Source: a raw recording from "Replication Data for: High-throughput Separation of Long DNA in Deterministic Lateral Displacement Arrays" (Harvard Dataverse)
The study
The authors drive purified, dye-stained DNA by pressure through PDMS micropillar arrays (deterministic lateral displacement), in which objects above a critical size are expected to be pushed sideways by the pillars while smaller ones follow the flow. They vary DNA length, concentration, pressure and device. There are no cells or enzymes.

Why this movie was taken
It is one of a series recording a mixture of phage T4 DNA (166 kbp, 8 µg/mL) and phage lambda DNA (48.5 kbp, 24 µg/mL) at the array inlet and outlet, at several pressures, to obtain lateral distributions of each DNA. This one shows the outlet region at 200 mbar, about 1,400 µm/s in the gaps. Grey is widefield fluorescence (Cy5 filter) of YOYO-3-stained lambda DNA; T4 was filmed separately, and pillars are unstained. Sample enters along one side, next to DNA-free buffer; flow is inferred to run bottom to top. Pillar pitch is about 18 µm, gaps 2.8 µm, row shift 1/50. 10x, 1.6 µm/pixel; 148 consecutive frames, 101.7 ms apart, about 15 s; exposure 100 ms. Moving DNA is motion-blurred and apparent pattern motion can be aliased; flow start time is unknown. Contrast is fixed, and brightness is not comparable between movies.

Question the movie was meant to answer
Where across the array width does lambda DNA leave at this pressure, and how steady is its stream?

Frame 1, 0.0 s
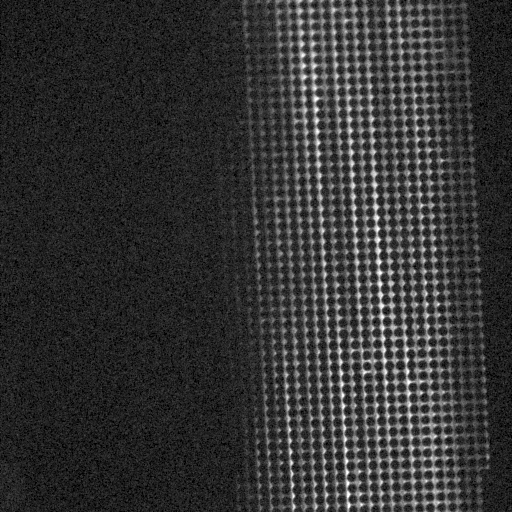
Lambda DNA, 48.5 kbp and stained with YOYO-3, is being carried by pressure-driven flow through a pillar array. At rest each molecule is a coil roughly a micrometre across, larger than the roughly 0.6 µm critical size that the usual rigid-sphere formula gives for these gaps and row shift [formula: PMC7770818]. Smaller objects zigzag with the flow, whereas larger ones are bumped along the tilted pillar columns. At about 1,400 µm/s through 2.8 µm gaps, however, shear and extension should deform coils faster than they can relax, so DNA's effective size is uncertain. The total DNA, 32 µg/mL, is probably below lambda's overlap concentration, about 100 µg/mL in a saltier buffer [from PMC10893274], though stretched molecules may still interact. T4, stained with a different dye, shares the flow unseen in this channel. The movie asks where lambda leaves and whether its stream is steady.

Flow is already established. Lambda fills a broad band of about twenty columns on one side. The sharp outer edge is the array's wall; the other edge fades over several columns into buffer with little detectable DNA. That buffer lane is narrow: the T4 recording of the same region shows an array about 30 columns wide, so most of the dark field lies outside it. Within the band, bright strands follow individual columns, and different columns are richest at different distances along the array, which could mean lane changes or successive packets. Each exposure averages molecules passing several pillars. One frame cannot establish displacement or steadiness.

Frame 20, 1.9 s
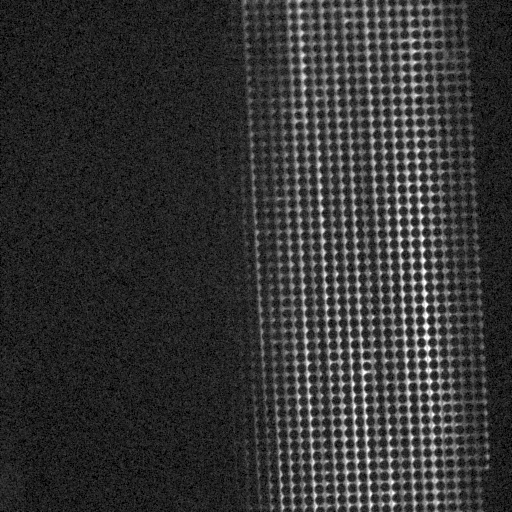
The stream of lambda holds its place while the DNA within it is continually replaced. At about 1,400 µm/s in the gaps, molecules should cross this field in roughly a second, so most of those seen at the start have probably left. The band nevertheless keeps its width and its fixed outer edge, with a faint, uneven flank toward the buffer.

Steadiness ends there. Bright strands form along different columns from moment to moment; the strongest begins mid-band and is now nearer the outer wall, but successive strands are probably different packets of DNA rather than one migrating. On the buffer-side flank, single columns brighten and fade, without lasting widening. Patchy delivery from upstream could cause this, as could interactions between coils in a viscoelastic solution, perhaps including the unseen T4; these frames cannot separate them. One irregular bright spot stays at the same pillar mid-band, probably trapped DNA or a pillar defect.

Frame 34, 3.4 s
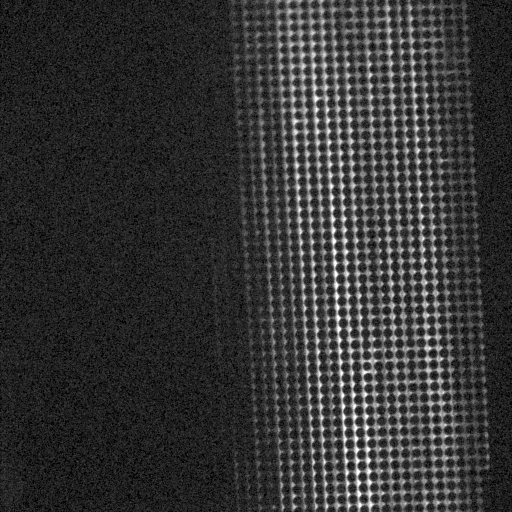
Lambda DNA keeps leaving in the same broad band against the outer wall, but its load within that band has been redistributed. The concentrated strand near the wall weakens within about half a second. DNA then becomes richer in several columns on the buffer-side half, and now peaks in a few mid-band columns. Fresh DNA must be arriving unevenly across the width, since this interval exceeds the expected transit time; it need not be the same molecules moving sideways.

The main strand now looks oblique, lying nearer the buffer downstream than upstream. Its DNA is not crossing columns: from about 2.5 s the richest supply at the upstream end steps from column to column toward the wall, and each load then runs along its own column. Older DNA downstream therefore marks where supply entered earlier. Either the supply itself is shifting, or loads in neighbouring lanes arrive out of step. The buffer-side flank brightens, then thins, while reaching about one column farther out at the downstream end: edge fluctuation, not established displacement. One very faint streak also crosses the buffer about six columns beyond the flank, so a trace of stained material travels far outside the band. The fixed bright spot persists.

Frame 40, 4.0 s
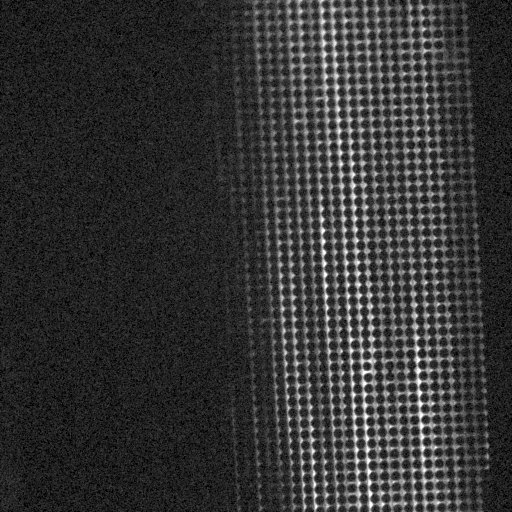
Fresh concentrated streams of lambda DNA are entering from upstream, which shows that the unevenness is being carried into this part of the array rather than arising only within it. One stream lights up wall-side columns at the upstream end and lengthens downstream over the last few frames. Another advances similarly along the band's buffer-side flank. Loads in these columns travel about five to six rows per frame, roughly 900 to 1,100 µm/s, fastest on the flank. Loads stretch over many rows, so the overall motion can be followed without row-to-row aliasing. That supports the inferred flow direction and fits molecules slowing where the passages widen between the gaps; transit through the field takes a little under a second.

The older mid-band strand persists, still slanting toward the buffer downstream, with DNA-poorer columns between it and the new wall-side stream. Faint single-column threads lie beyond the flank, but the band as a whole neither shifts nor widens. Uneven loading now looks important, though whether inlet supply or coil interactions farther upstream created it remains unresolved.

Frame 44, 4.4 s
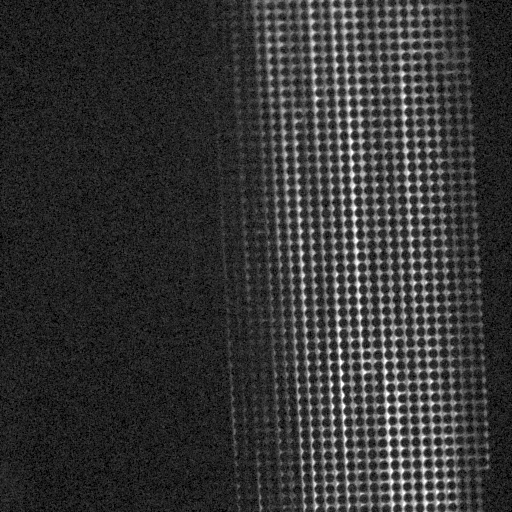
The lambda DNA travels as discrete concentrated packets that enter on different columns, so the outlet stream is uneven because its load is being carried through. The wall-side packet moves downstream with its trailing end visible behind it, leaving less-loaded columns. A new packet then enters a few columns nearer mid-band, with richer DNA across several wall-side columns. The mid-band strand also ends from upstream, and another replaces it about two columns toward the buffer. These ends advance about five or six rows per frame, roughly 900 to 1,100 µm/s.

On the buffer flank, the outermost well-loaded columns empty upstream while a faint isolated thread lengthens downstream: the edge fluctuates by column without shifting the band. The fixed bright spot dims as its strand passes, favouring a pillar irregularity over permanently trapped DNA. What forms the packets upstream, supply or coil interactions, remains open.

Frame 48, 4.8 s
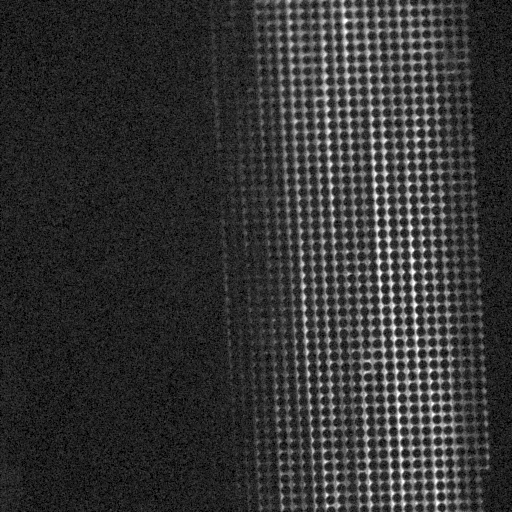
The outlet stream is being restocked packet by packet, and each packet of lambda DNA keeps to its own columns as the flow carries it. The packet that entered between mid-band and the wall now loads much of the array length, and the replacement mid-band strand follows; both travel five to six rows per frame, about 900 to 1,000 µm/s. Keeping to a column is not the same as going straight: the columns tilt toward the buffer relative to the array's overall flow, so this is also what bumped DNA would do.

On the buffer flank, the emptied stretch moves downstream, so the band's well-loaded edge retreats by two or three columns there. New DNA then refills those columns from upstream, while the isolated outer thread passes along its column with its trailing end fading. This brief narrowing and refilling fits uneven upstream loading.

Small bright spots stay at the same pillars as packets pass, probably marking local pillar irregularities. The frames still cannot show whether supply or interacting coils created the packets.

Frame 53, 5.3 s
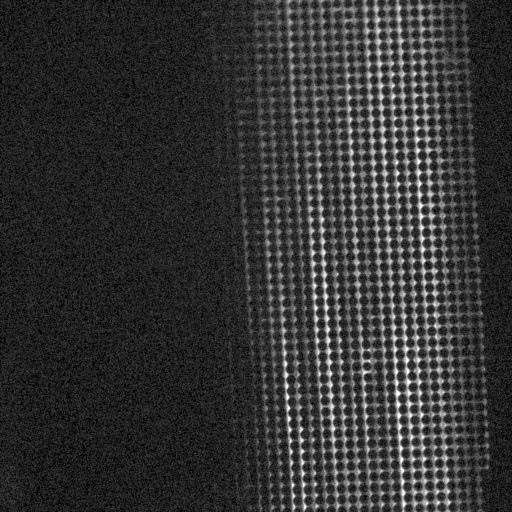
The retreat of lambda DNA from the buffer flank was temporary: fresh packets now restock it, while DNA already in the array is swept out downstream. A concentrated two-column packet enters on the buffer-side half of the band and travels at about 1,000 µm/s. A second packet follows a few columns closer to the buffer at about 1,100 µm/s, and a fainter thread forms outside it.

Midway along the array, the well-loaded edge therefore regains two or three columns. The earlier outer thread has meanwhile drained away, so the band's outermost reach does not widen. Near the wall, the concentrated strands also turn over, and another enters from upstream.

These edge changes travel with the DNA, supporting uneven loading upstream. Flank and wall-side packets enter at nearly the same time on separate columns. That could mean lateral structuring upstream, by interacting coils or patchy inlet mixing. But lanes do not run at one speed: flank loads outrun those in mid-band and near the wall, so even a pulse fed evenly across the width would arrive column by column after a long array. Staggered arrival alone therefore cannot reveal how packets form.

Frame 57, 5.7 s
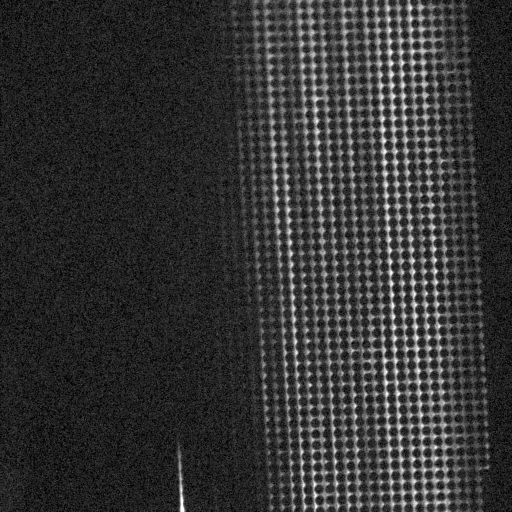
A dense, DNA-bright object has now entered near the far side of the buffer lane, about seven columns beyond the lambda band. The array is only about 30 columns wide, judging from the T4 recording of the same region, so this object runs just one lane in from the opposite wall. Its tip just appears at the upstream end, then advances about five rows in a single frame, roughly 900 to 1,000 µm/s, so it travels with the flow. It stays in one column and brightens toward its tail. As a moving front blurred by the exposure would leave such a ramp, it is probably an extended tangle or train of coils rather than one lambda molecule. Its place beside the far wall is where something bumped across most of the array would end up. A stray stained particle remains possible, and no displacement is visible here.

The band itself continues its turnover. The flank packets move downstream, giving the downstream edge about two more columns, while behind them the outermost upstream columns empty. The main wall-side strand is replaced by one about three columns nearer mid-band. The bulk of the lambda therefore still leaves toward its own wall, with rare material far outside it.

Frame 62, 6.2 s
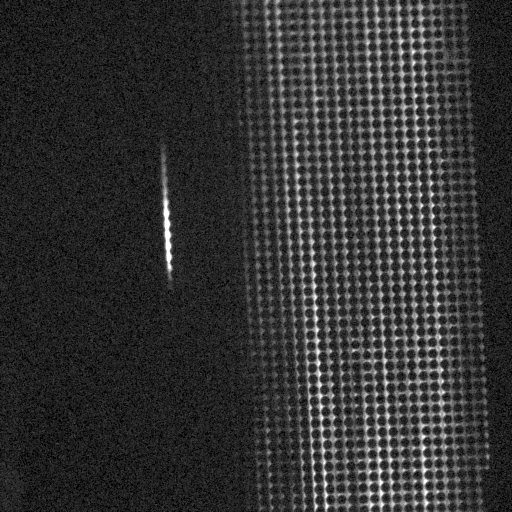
The dense object is a cohesive DNA-rich body carried along near the far wall, not a stray burst of dissolved lambda. It enters completely and travels at a steady five to six rows per frame, about 930 µm/s, without spreading or shedding a visible trail. Its streak spans roughly 13 rows, but motion blur explains only five or six. Its real length is therefore probably over 100 µm, longer than a stretched lambda or T4 molecule, so a multi-molecule tangle or stained fibre is more likely. It keeps to one column for nearly 30 rows. That is compatible with bumping, but a zigzagging object would change lanes only about once per 50 rows, so the mode stays undecided.

Within the band, the previous flank packet washes downstream. A concentrated two-column packet replaces it about two columns nearer mid-band, while thinner DNA extends about one column farther into the buffer. The profile sharpens and reshapes without the whole stream shifting.

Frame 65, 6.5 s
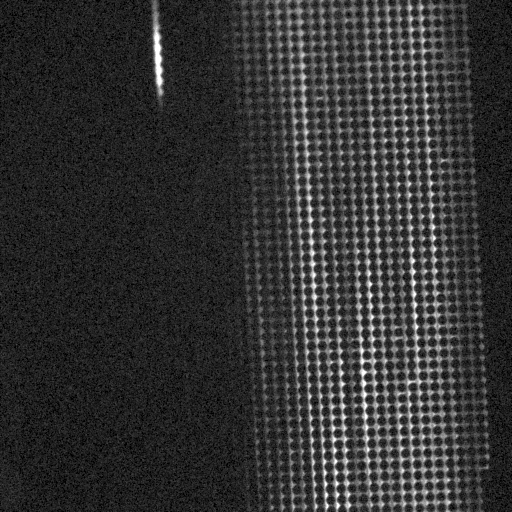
The dense DNA-rich body is being flushed out beside the far wall, separate from the lambda band. It advances about 5.4 rows per frame, roughly 930 µm/s, and its leading end has now left downstream while its compact tail remains visible. Its speed and streak stay nearly constant, supporting a cohesive body. Its path has stayed parallel to the tilted columns for over 40 rows, and together with its place near the opposite wall this makes earlier bumping more plausible. One lane change per 50 rows could still have been missed, however, and the pillars around it are unlit.

Within the band, the two-column flank packet advances at a similar speed and now loads nearly the whole visible length. As the previous flank packet leaves, the well-loaded edge retreats about two columns downstream, with only thin DNA outside it. Fresh DNA enters upstream just wallward of the packet, and another strand travels through mid-band. Lambda's exit region therefore holds, but its load keeps changing, still consistent with structure inherited from upstream.

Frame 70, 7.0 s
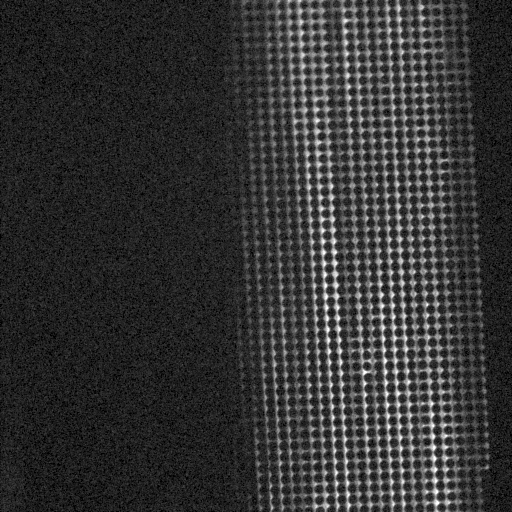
The lambda stream keeps turning over column by column while its exit region holds. The DNA that was entering just wallward of the flank packet has moved downstream and become the main strand, about two columns nearer mid-band. It succeeds the older packet as that one washes out, so this is replacement rather than the same molecules shifting. The former mid-band strand moves downstream at about five to six rows per frame, and a new wall-side packet enters upstream in the last two frames.

On the buffer flank, thin DNA restocks several outer columns from upstream, but the well-loaded edge does not move out with it.

The dense body has gone and left its lane dark, so it shed no detectable DNA and nothing followed it: a rare event, not a second lambda stream. The mid-band fixed spot stays after its strand leaves, again favouring a local irregularity, though some held DNA remains possible.

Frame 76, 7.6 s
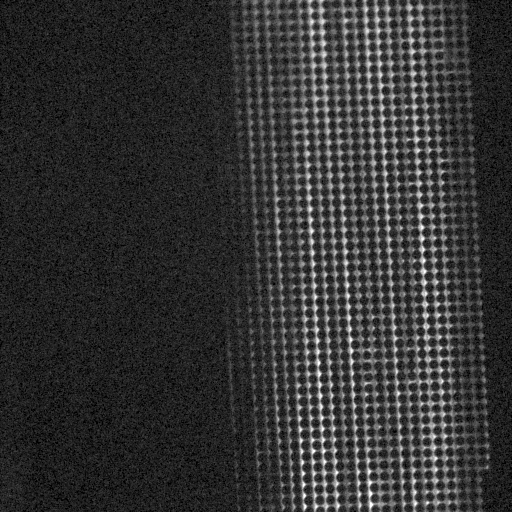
The wall-side packet that had just entered crosses most of the array, carried by the flow and confined to the same few columns. It advances about five to six rows per frame, roughly 900 to 1,000 µm/s. Because the columns themselves tilt away from this wall relative to the array's overall flow, holding one column is compatible with bumping and does not argue against displacement; zigzagging molecules should on average slip wallward by one column about every 50 rows. Over less than one such period, and without a tracer for the fluid, the mode cannot be settled.

The concentrated two-column strand washes downstream, leaving only a weaker remnant there. Two thinner strands replace it from upstream, one nearer the buffer and one nearer mid-band, with less-loaded columns between. The lateral profile is therefore flatter, probably because new DNA arrives less concentrated rather than because the old strand divided.

On the buffer flank, the outermost well-loaded columns thin upstream, while earlier sparse DNA reaches the downstream end. A faint isolated thread now runs beyond that edge, showing that low-level leakage recurs without moving the bulk. The fixed mid-band spot dims markedly, so its brightness depends on passing DNA; a local irregularity or transiently held DNA could explain this.

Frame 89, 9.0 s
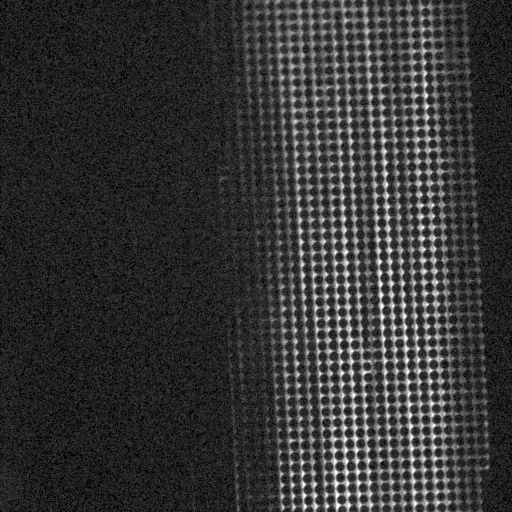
Lambda DNA is now more evenly spread within its band, while traces leak out alone into the buffer. A faint streak enters about three columns beyond the flank, follows a single column across the field and leaves. It covers about 8 rows per frame, about 1,350 µm/s, and is about as long as that travel. Blur can therefore account for its length, suggesting a small clump or perhaps one molecule, unlike the earlier dense body. It outruns the band's loads, which move at about 900 to 1,100 µm/s, fastest on the flank. Speed therefore seems to rise from the wall side toward this DNA-poor lane, perhaps because less DNA makes the fluid less viscous there or slows its neighbours less; differences between objects remain possible.

Within the band, a narrow mid-band strand gives way to one a few columns nearer the wall. Fresh DNA then loads columns on the flank from upstream, as sparser DNA outside drains. The edge becomes steeper, without lasting displacement. The fixed spot brightens as the mid-band strand crosses it and dims afterwards, again tracking passing DNA.

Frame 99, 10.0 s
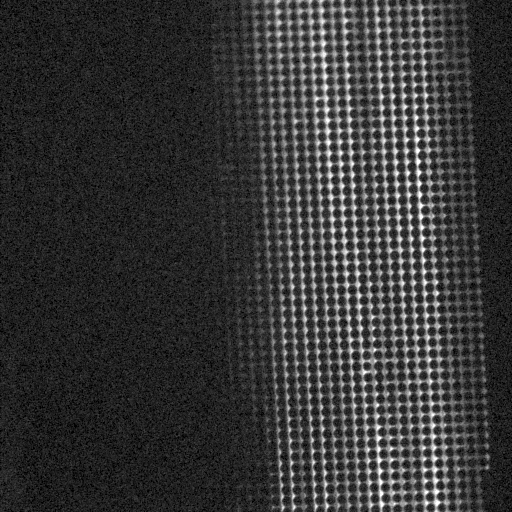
Lambda DNA keeps leaving through the same lanes, while a sharp-edged load on its buffer flank passes through and is replaced. This load fills the downstream edge columns by about 9.7 s. Behind it the flank thins gradually, then a new concentrated two-column edge enters from upstream. The edge therefore steepens, softens and steepens again as packets pass, with no lasting shift. Faint outer threads move downstream along their columns and drain away, so leakage remains intermittent.

Within the band, a strand yields to DNA about five columns nearer the buffer. The richest supply then steps wallward again at the upstream end, by about three columns in under a second, so the new strand lies obliquely, nearer the buffer downstream. Each load still follows its tilted column, and another strand advances on the wall-side half.

The outermost three or so columns beside the wall stay DNA-poor, and the little DNA there moves more slowly than in mid-band. The wall's geometry alone is not the reason, since in a companion recording at 1,000 mbar lambda fills these lanes almost to the wall, while at 100 mbar the poor margin is about a column wider. A margin that shrinks as flow quickens would fit coils bumped away from the wall and deforming more at high speed, though uneven delivery could contribute.

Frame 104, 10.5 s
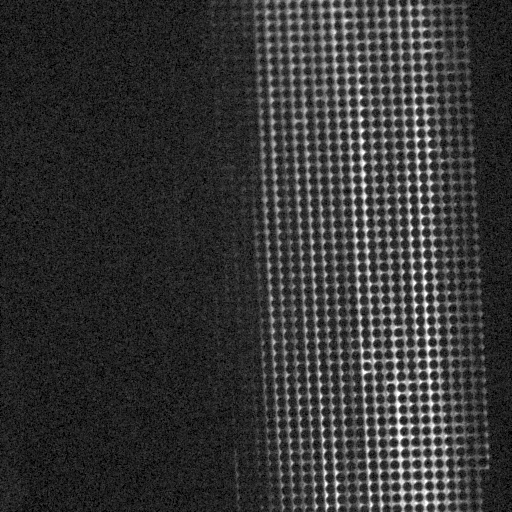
Lambda DNA keeps its exit lanes while the flank load that entered by 10.0 s is carried through. It advances about six rows per frame, roughly 1,000 to 1,100 µm/s, and leaves a steep edge along most of the array. That edge lies about one column farther out midway, but the sparse DNA outside it drains as it arrives, so the profile sharpens rather than the whole stream shifting. At the upstream end, the edge is already softening again.

In mid-band, the older strand washes out and a narrower one follows. Behind it, DNA enters concentrated about two or three columns nearer the wall, continuing the wallward steps seen at 10.0 s. These are successive loads in successive columns, not one strand drifting, since each keeps its column as it travels. As flank lanes run faster than wall-side ones, loads that began level upstream would arrive in this order. The wall-side strand, by contrast, stays loaded over nearly the whole length, so some lanes receive DNA more steadily than others. This again suggests lateral structure inherited from upstream. A faint thread enters about three columns beyond the flank, showing that leakage recurs.

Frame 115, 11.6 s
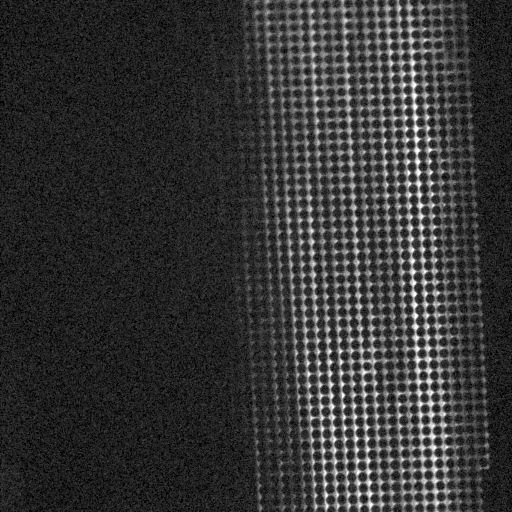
Lambda DNA keeps its broad exit region, but its buffer flank now splits into a concentrated inner edge and a sparse fringe. The edge load noted at 10.5 s washes downstream, and a more concentrated load replaces it from upstream, with its edge about two columns nearer the wall. Outside it, thin DNA occupies separate columns and keeps its reach, at most about one column farther into the buffer. The dense edge thus retreats while the fringe stays, so the stream is not shifting as one body. Lambda coils should diffuse only about a micrometre during transit, far less than a column pitch, so lane contrasts made upstream could easily survive here.

In mid-band, the old strand leaves and narrow ones pass on its flank side, ending with a more even load. The wallward succession of rich loads reaches the wall-side columns by about 10.7 s, and the strand there is then replenished in nearly the same columns for about a full transit, making it the steadiest lane of this interval. The isolated outer thread drains downstream, again showing only intermittent leakage.

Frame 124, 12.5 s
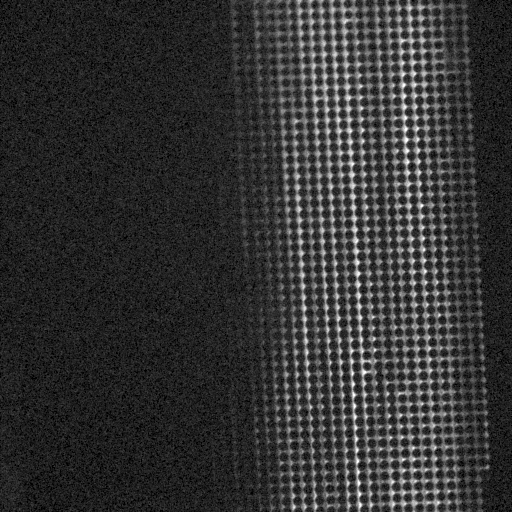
The lambda stream's strongest lane now weakens, because the wall-side strand receives less DNA from upstream. Its supply falls by about a third by 12.2 s, and at 12.5 s the richer DNA survives mainly in the downstream half, consistent with transport at about 1,000 µm/s. Even this lane is therefore fed in long pulses rather than at a constant rate, although it does not run empty.

As it thins, a narrow mid-band strand becomes as rich as any at the upstream end and follows its tilted column.

On the buffer flank, the dense edge and sparse fringe seen upstream at 11.6 s have moved downstream together, the outermost thread trailing off behind. Softer loading then refills two or three outer columns from upstream. The split edge was therefore carried through. Lambda's exit region holds, but its internal profile changes within about a transit time, and what structures it upstream remains unresolved.

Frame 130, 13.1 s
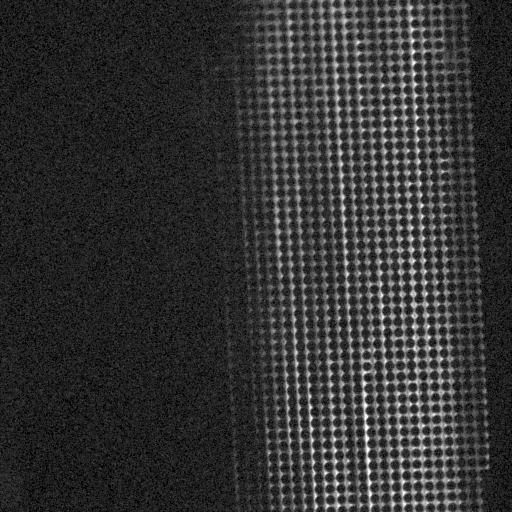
Lambda DNA keeps its exit region while the split flank from 12.5 s is swept out and softer loading moves through behind it. That loading widens the band: near the downstream end, the well-loaded edge lies about two columns farther into the buffer but fades gradually. Two narrow strands follow upstream along the inner flank. Beyond them, faint threads travel downstream along separate columns and another persists upstream, so leakage remains sparse and intermittent.

In mid-band, the main strand is replaced by one about one column nearer the buffer. Another concentrated strand then enters one or two columns on the wall side, advancing roughly five rows in the last frame. Offsets between successive packets thus go both ways here, showing where supply enters rather than sideways movement of DNA already in the array.

The wall-side lane narrows but stays loaded after the packet present at 12.5 s should have left, so a weaker supply continues. Uneven upstream loading still explains these changes best, while the roles of inlet mixing and coil interactions remain unresolved.

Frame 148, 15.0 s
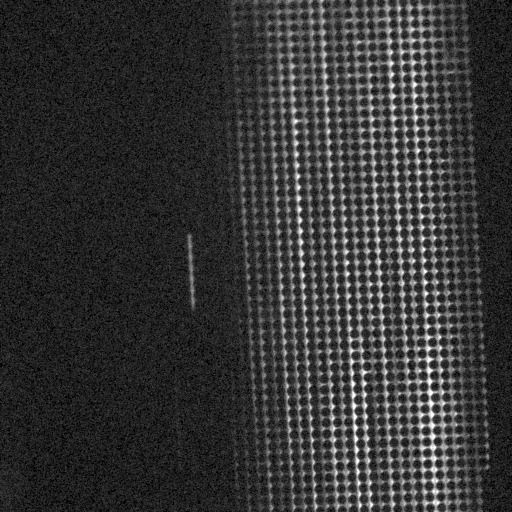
A second bright DNA-rich body travels through the buffer, four to five columns beyond the sparse fringe, while lambda DNA keeps its broad exit region near the wall. The body advances six to seven rows per frame, roughly 1,150 µm/s, and blur can account for its whole streak, so it is compact, probably a clump. A fainter object passes earlier, about one column farther out, at roughly 1,350 µm/s. The long body at 6.2 s managed only about 930 µm/s. Large bodies may drag on pillars, but that one ran one lane from the far wall, and flow may be slower there, as DNA is beside the sample-side wall; the two causes cannot be separated here.

Within the band, a short inner-flank packet moves downstream, a two-column mid-band strand follows, and wall-side columns reload strongly in two pulses. Thin DNA extends about two columns outward upstream, but the dense load does not follow.

Over 15 s, lambda's exit region is therefore steady, with an edge that wanders but shows no trend, while its internal load is not steady. Its loads have kept to the tilted columns, as bumped DNA would, but net displacement and separation still require inlet and T4 profiles and a fluid tracer.

